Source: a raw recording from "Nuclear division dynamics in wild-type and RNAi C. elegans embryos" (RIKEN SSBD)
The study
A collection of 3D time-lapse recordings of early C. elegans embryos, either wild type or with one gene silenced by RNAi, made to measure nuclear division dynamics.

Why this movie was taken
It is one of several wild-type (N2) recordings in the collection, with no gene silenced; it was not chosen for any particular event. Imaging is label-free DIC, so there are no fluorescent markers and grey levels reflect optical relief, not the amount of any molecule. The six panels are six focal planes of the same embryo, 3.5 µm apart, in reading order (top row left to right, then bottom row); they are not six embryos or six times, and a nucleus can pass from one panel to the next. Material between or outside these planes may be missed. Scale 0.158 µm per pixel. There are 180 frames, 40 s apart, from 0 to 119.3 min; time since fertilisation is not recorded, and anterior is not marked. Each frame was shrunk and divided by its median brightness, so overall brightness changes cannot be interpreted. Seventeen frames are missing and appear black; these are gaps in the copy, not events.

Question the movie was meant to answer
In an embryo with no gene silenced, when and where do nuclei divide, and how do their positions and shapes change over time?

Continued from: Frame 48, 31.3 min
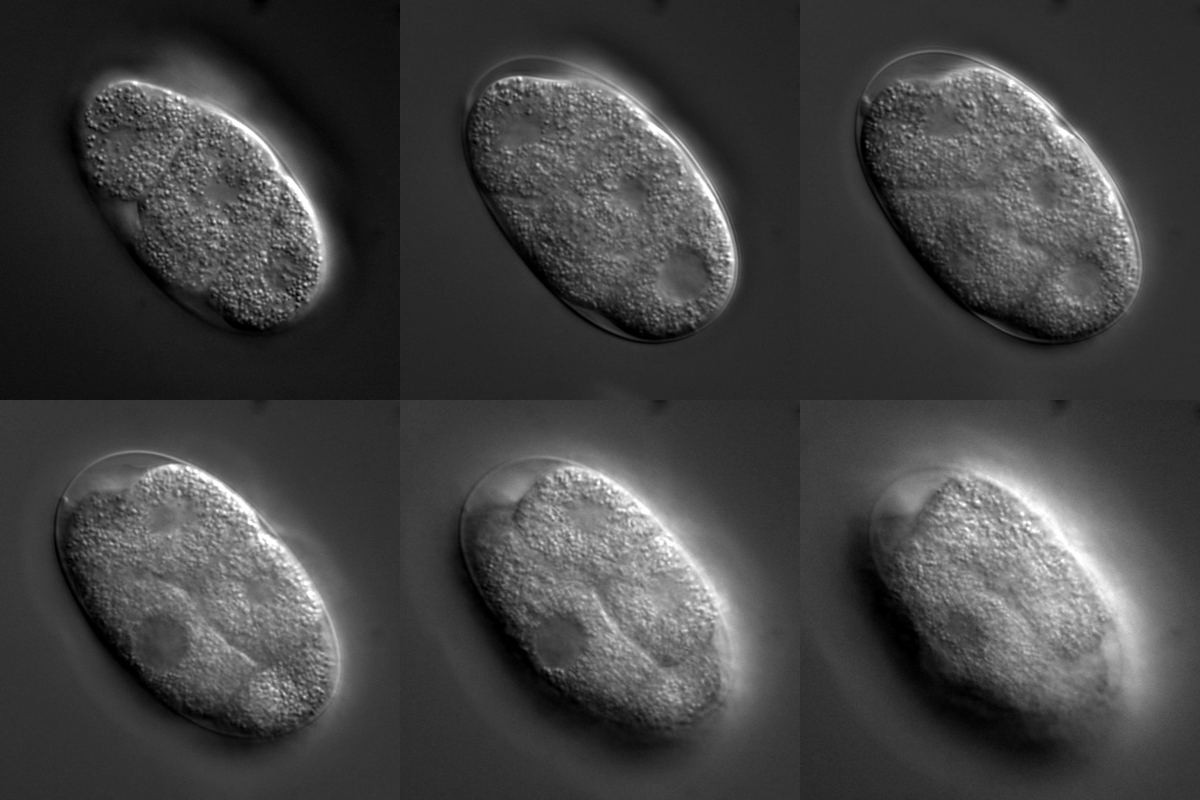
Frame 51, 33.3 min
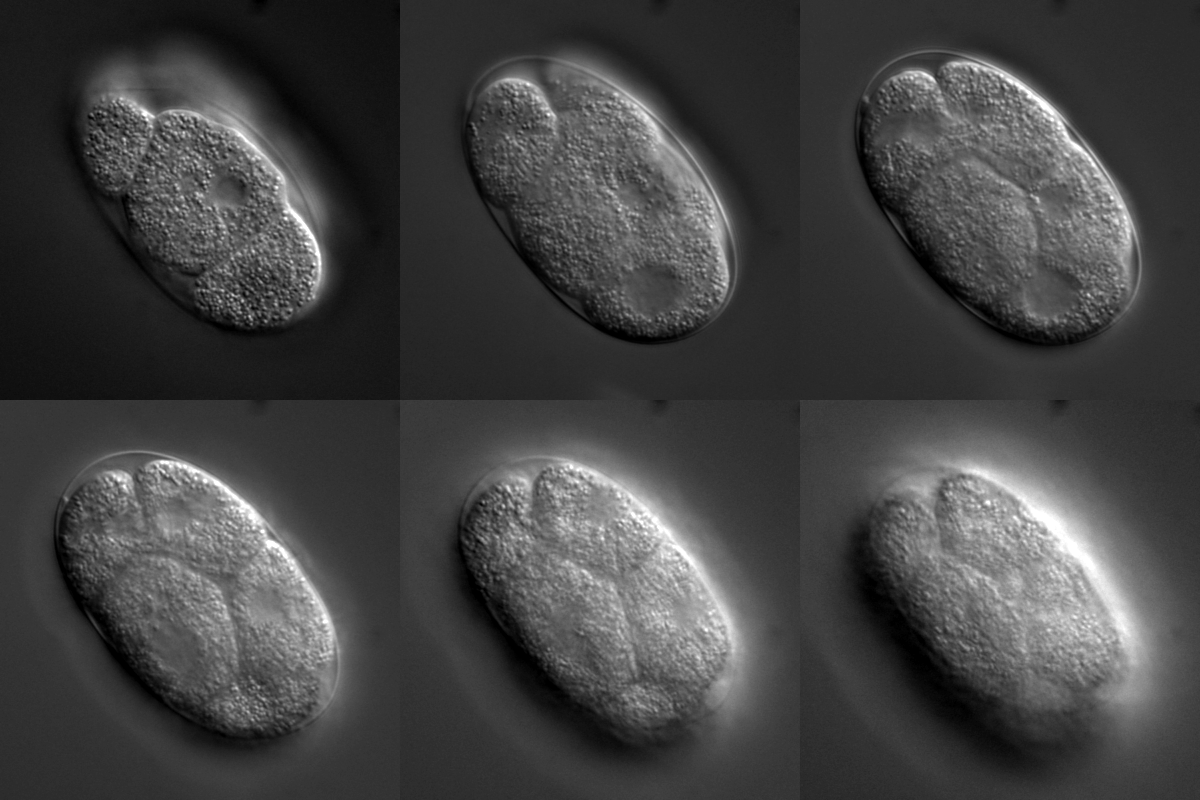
ABa and ABp have probably finished dividing, giving a six-cell embryo, while EMS has just followed them into mitosis. The ABa furrow was a notch at 32.0 min and is now a cleft through the second to sixth planes. The ABp daughters lie largely one above the other: a compact nucleus has re-formed in the first plane, and the sister's clear patch is in the third and fourth. Their shared membrane lies nearly parallel to the focal planes, so its closure is not directly resolved.

The shallow ABa daughter has swung into the deep anterior gap, so that gap was transient. The shallow ABp daughter sits slightly anterior of its sister. This fits the left-right skew known from other work, where actomyosin-driven chiral flow shifts left daughters (ABal, ABpl) forward, but these identities are tentative.

EMS's round nucleus, still clear at 32.0 min, is now a vague patch, indicating envelope breakdown, and EMS bulges convexly, probably through mitotic cortical tension. P2's nucleus remains discrete, though oval, preserving its lag.

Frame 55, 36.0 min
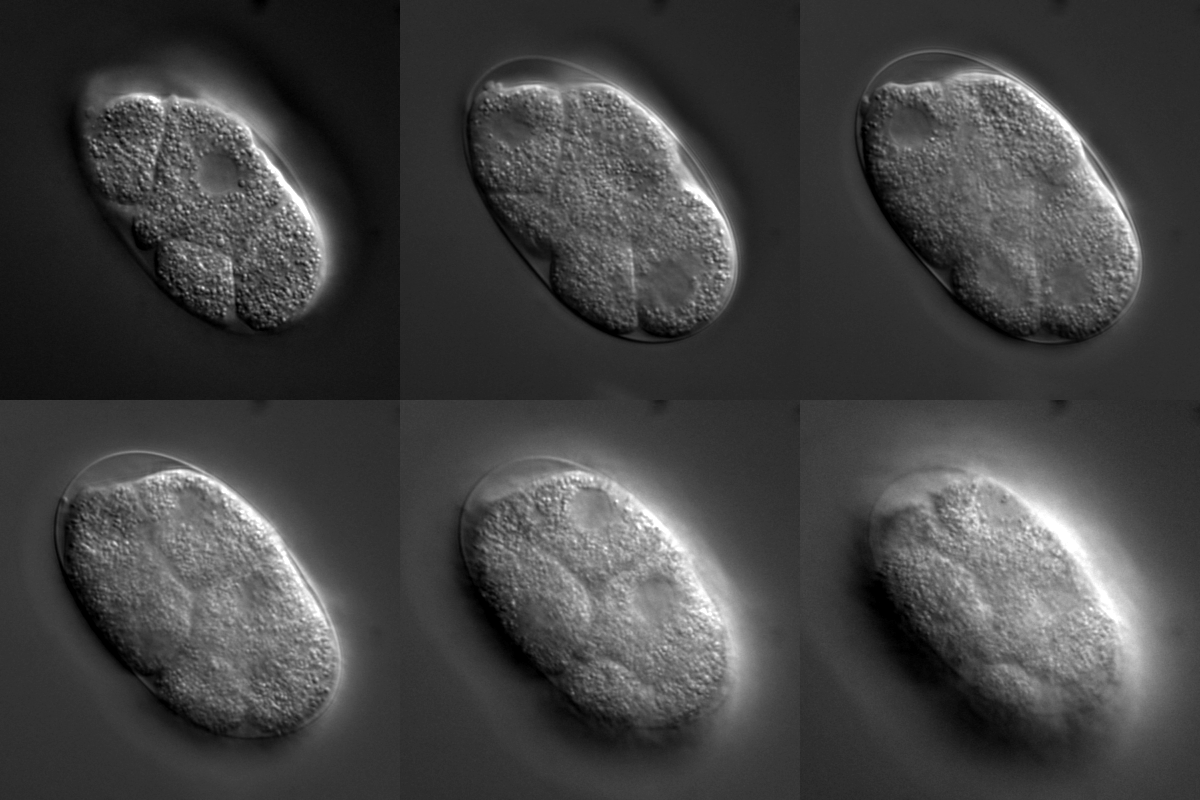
EMS has probably divided into an anterior MS and a posterior E, bringing the embryo to about seven cells, although the full partition between them is not resolved at every depth. EMS elongated and indented ventrally, and by 35.3 min one end had pushed up into the first and second planes beside P2. This presumptive E has a clear patch, probably a re-forming nucleus, and a straight contact with P2, while MS rounds up in the deeper planes. The spindle therefore probably ran anterior–posterior with a tilt in depth. In other work, P2's Wnt and Src signals orient that spindle and specify the contacting daughter as E, the gut founder.

Four round AB-descendant nuclei now confirm that both ABa and ABp divided; all have re-formed and enlarged. The ABa daughters' anterior cleft flattened between 34.0 and 36.0 min, leaving a wider gap beneath the shell, probably as mitotic tension relaxed and adhesion compacted the cells.

P2's nucleus was enlarged and crisp at 35.3 min but now has a softer outline, possibly approaching mitosis.

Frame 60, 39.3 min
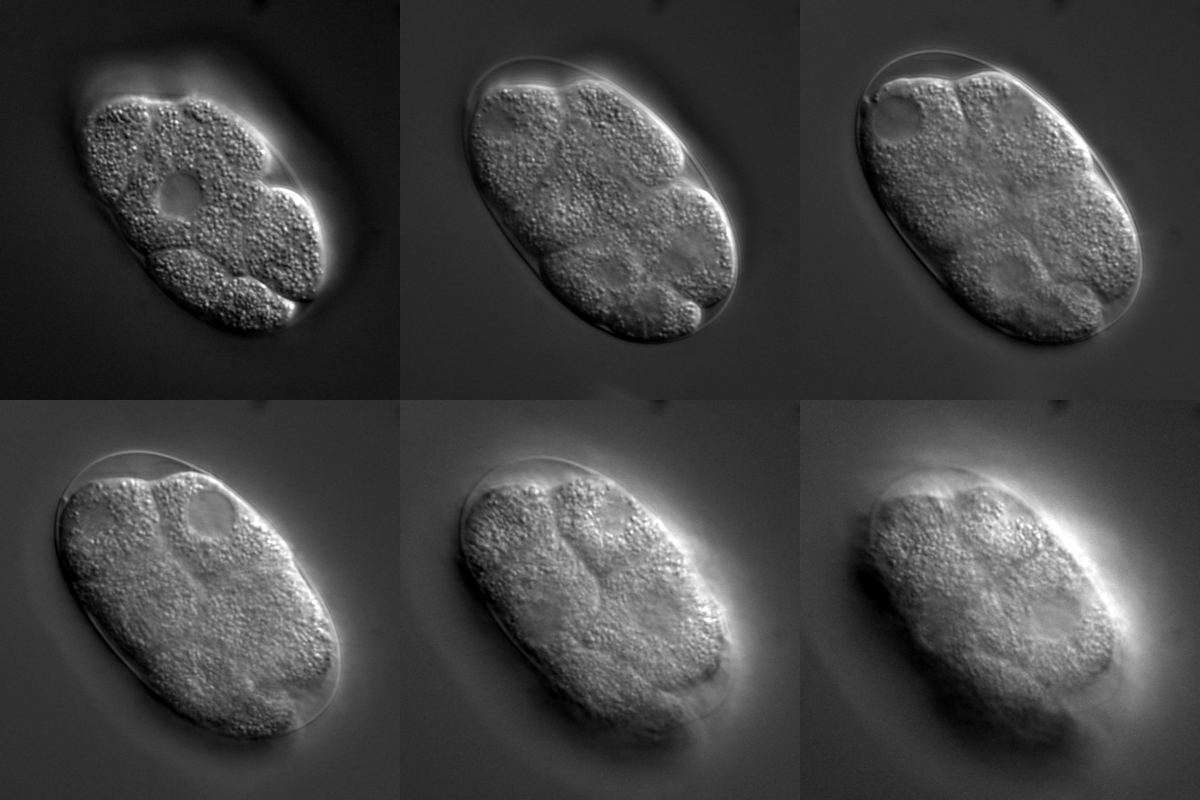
P2 has completed its lagging mitosis and is dividing, probably into a larger dorsal C and a smaller ventral P3, taking the embryo to about eight cells. P2's crisp nucleus was lost by about 36.7 min, supporting the suspected approach to mitosis. Its groove against the neighbouring ABp daughter then deepened, probably through mitotic rounding. A posterior notch appeared at 38.0 min and became a cleft within 40–80 s. P3 lies against E, matching the polarity reversal known from other work, which places germline fate beside the gut founder. Closure at every depth is not resolved, but C already has a pale nuclear area in the second plane.

E's round nucleus in the second and third planes strengthens the case that EMS divided. All four AB-descendant nuclei remain discrete. The shallow ABp nucleus moved ventrally while its sister sank into the sixth plane and one ABa nucleus rose into the fourth, so cells are repacking, perhaps pushed by P2's division. The anterior cleft also reopened by 39.3 min, possibly from renewed AB cortical tension before mitosis.

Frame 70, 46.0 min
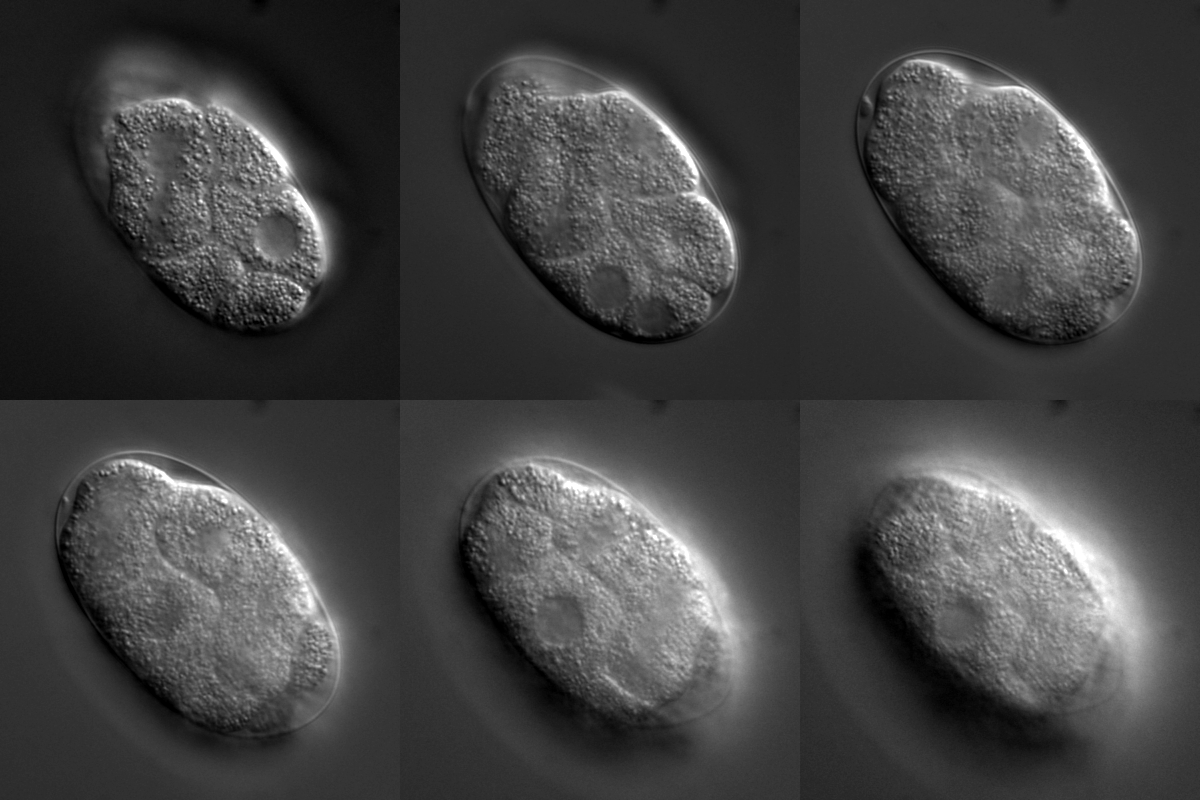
The four AB granddaughters are entering their fourth-round mitosis nearly together, while MS, E, C and P3 remain in interphase. The shallow ABp daughter had a round nucleus at 42.7 min. It turned vague and oval by 44.0 min and was an elongated clear zone by 44.7 min, so its envelope has broken down. That zone is now long and ragged, running roughly anterior-posterior, consistent with anaphase. Both ABa nuclei have also lost their crisp outlines; the deep ABp daughter is harder to judge. Breakdown falls about 14 min after the previous AB round, similar to the interval before it.

C's nucleus formed and grew in the first plane, P3's is now discrete in the second, and MS's is distinct in the fifth, confirming the earlier EMS and P2 divisions.

Between 44.7 and 46.0 min, the ventral-side ABa daughter pushed into the anterior gap and the cleft shifted dorsally. Elongating spindles and mitotic cortical tension probably drive this repacking within the rigid shell. Completed AB cleavages are not resolved, so the count remains about eight.

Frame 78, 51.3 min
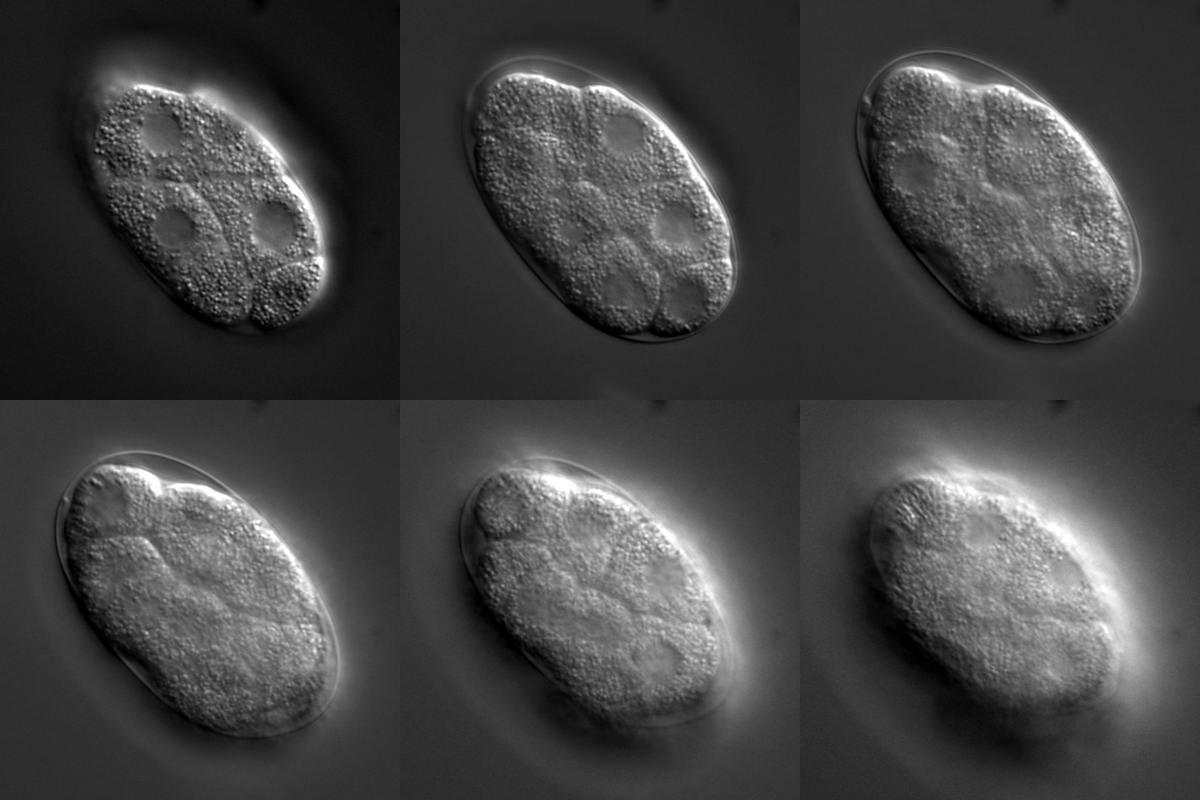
The AB lineage has probably completed the fourth division round, counting the zygote's as the first, bringing the embryo to about 12 cells: eight AB descendants plus MS, E, C and P3. In the shallow ABp daughter, a boundary had cut the elongated spindle zone by 48.0 min, confirming anaphase; discrete anterior and posterior nuclei had re-formed in the first plane by 50.7 min. Round clear nuclei in the second and third planes and several in the fifth and sixth fit the other AB divisions, though not every partition is resolved.

MS has now probably entered mitosis. Its round nucleus in the fifth and sixth planes has given way to an elongated, vague clear zone, about 15 min after its birth. E, C and P3 still have discrete nuclei; E's slightly soft outline may precede its own division.

C bulged at 46.7–48.0 min, then flattened with its nucleus intact, so dividing neighbours probably squeezed it. P3 has shifted dorsally beside C, with a cleft opening against E, suggesting the posterior cells are also repacking.

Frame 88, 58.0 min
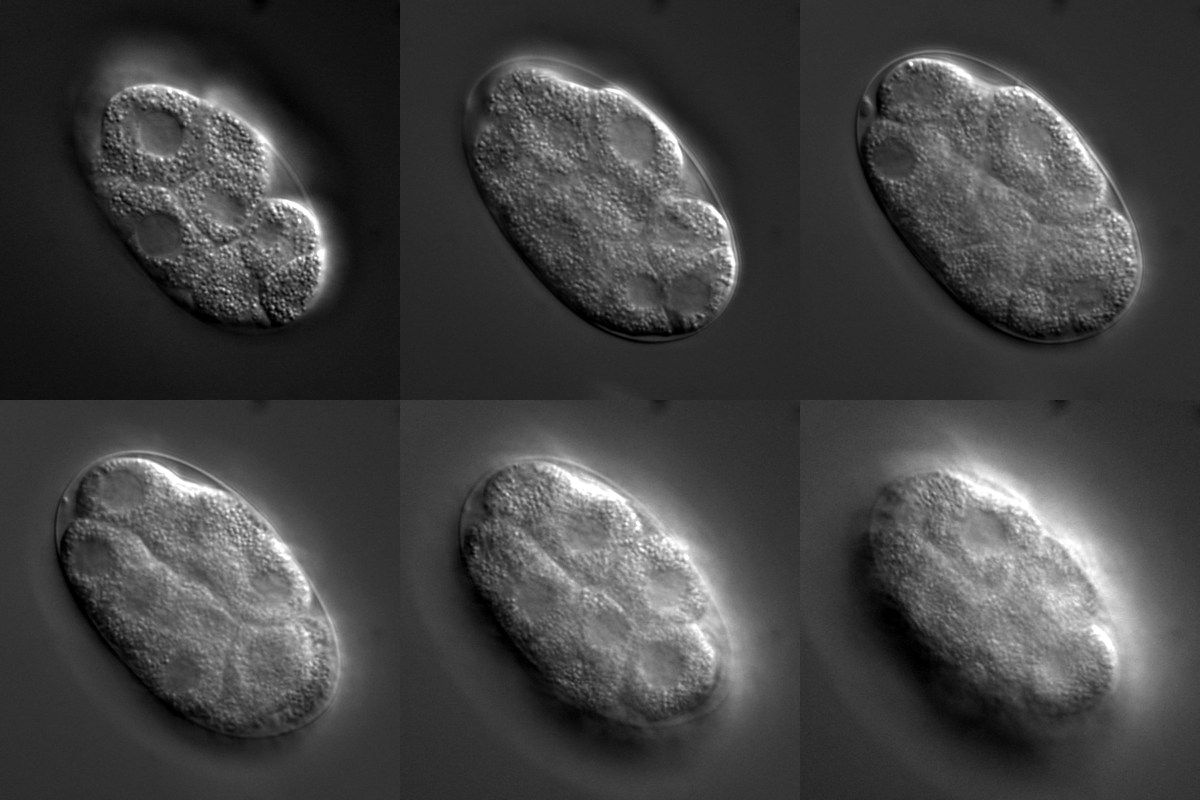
The E, MS and C founder cells have now probably all divided, bringing the embryo to about 15 cells with P3 alone undivided. E's soft outline did precede mitosis: its nucleus was lost by 53.3 min and a rounded cell had pushed into the first plane beside P3 by 54.0 min. That cell's nucleus now lies next to P3's in the second plane, as the shallower, more posterior E daughter. The sister is probably the bounded cell near the ventral surface in the fourth plane, more anterior, whose nucleus had re-formed by 56.7 min. In the fourth and fifth planes a rounded ventral cell had partitioned off by 53.3 min, and two deep nuclei now lie side by side in the fifth plane, consistent with MS division.

C's sequence is clearest. Its nucleus swelled, softened and became oval by 54.7 min; by 56.7 min C was elongated and being partitioned, and two nuclei are now separated in the first plane. Mitotic rounding and furrowing probably opened the dorsal gap against the AB neighbour.

P3 keeps a nucleus, extending its lag behind sister C. Visible AB nuclei have enlarged but stay discrete, so their next round has not evidently begun.

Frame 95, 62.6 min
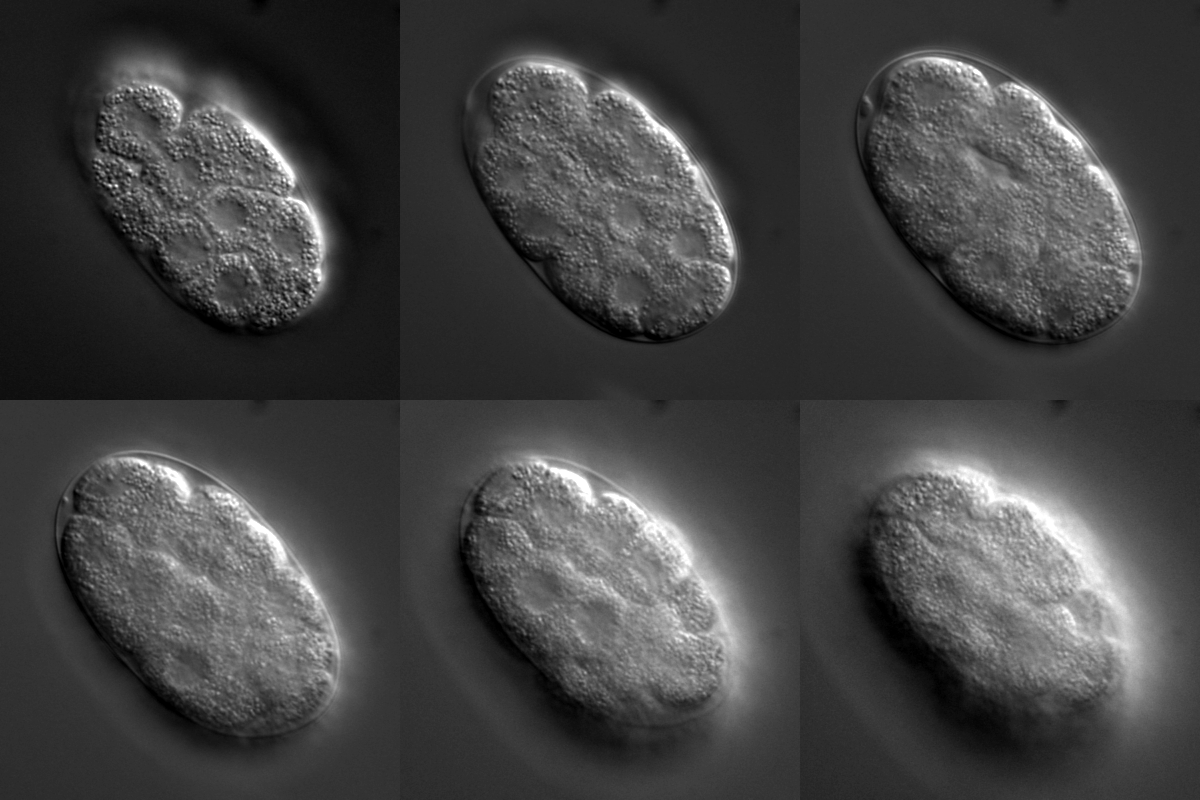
Most, probably all, of the eight AB descendants have entered their fifth-round mitosis nearly together, while C, E and MS daughters remain in interphase. AB nuclei were still discrete at 59.3 min, then lost their outlines around 61–62 min in shallow and deep planes, leaving vague or stretched clear zones consistent with envelope breakdown. This comes about 17 min after the previous AB round, so the AB cycle has slowed slightly. Two nuclei still lie side by side in the fifth plane, probably the MS daughters.

The anterior-dorsal saddle between AB cells has sharpened into a cleft that reaches the first plane from 62.0 min, and a ventral notch has opened. Mitotic rounding probably drives both, although furrowing could contribute; completed AB cleavages are not resolved.

The dorsal gap beside C has closed, probably as its daughters relaxed and adhered. The shallow E-daughter nucleus has risen into the first plane, while its presumed sister stays near the ventral surface in the fourth. P3's large nucleus was distinct at 59.3 min, softened from 60.0 min and has now faded in place, so P3 has probably entered mitosis at about the time of the AB wave.

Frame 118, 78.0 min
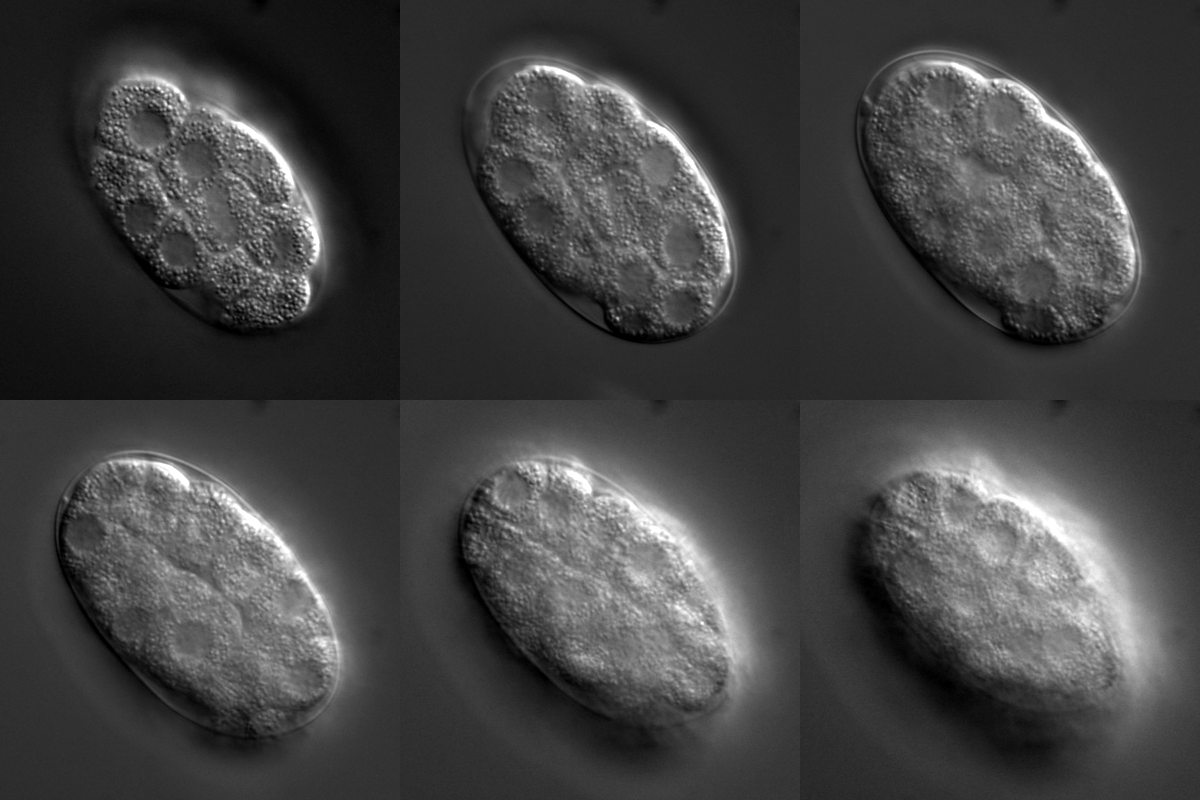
The AB lineage has probably completed the fifth division round and returned to interphase, bringing the embryo to about 24–26 cells. Small round nuclei had re-formed in shallow and deep planes by 65.3–68.0 min and have since enlarged. Several remain discrete at 78.0 min, some 16 min after the last breakdown, so the cycle is not shortening.

The presumptive MS daughters kept paired nuclei in the fifth plane until 68.0 min and had lost both by 70.6 min, suggesting near-synchronous mitosis; at 72.0 min new rounded, bounded lobes lay there, consistent with their cleavage. A small, granular cell became distinct at the posterior tip from 64.6 min and later showed a nucleus, so P3 has probably divided, with this cell perhaps P4. The anterior C daughter, whose nucleus stayed beneath the first-plane surface from 58 min, has lost its round outline since 77.3 min and now holds an elongated clear zone, so it is probably in mitosis.

Both E daughters still have intact, unusually long-lived nuclei, and both have moved. The shallow one has gone from the first and second planes into the second and third. Its presumed sister in the fourth plane has drawn away from the ventral outline, from about 6 µm at 61 min to 11 µm now. This supports early ingression, which other work places at the 26-cell stage for Ea and Ep [PMC3583717] and attributes to apical actomyosin; general repacking could contribute.

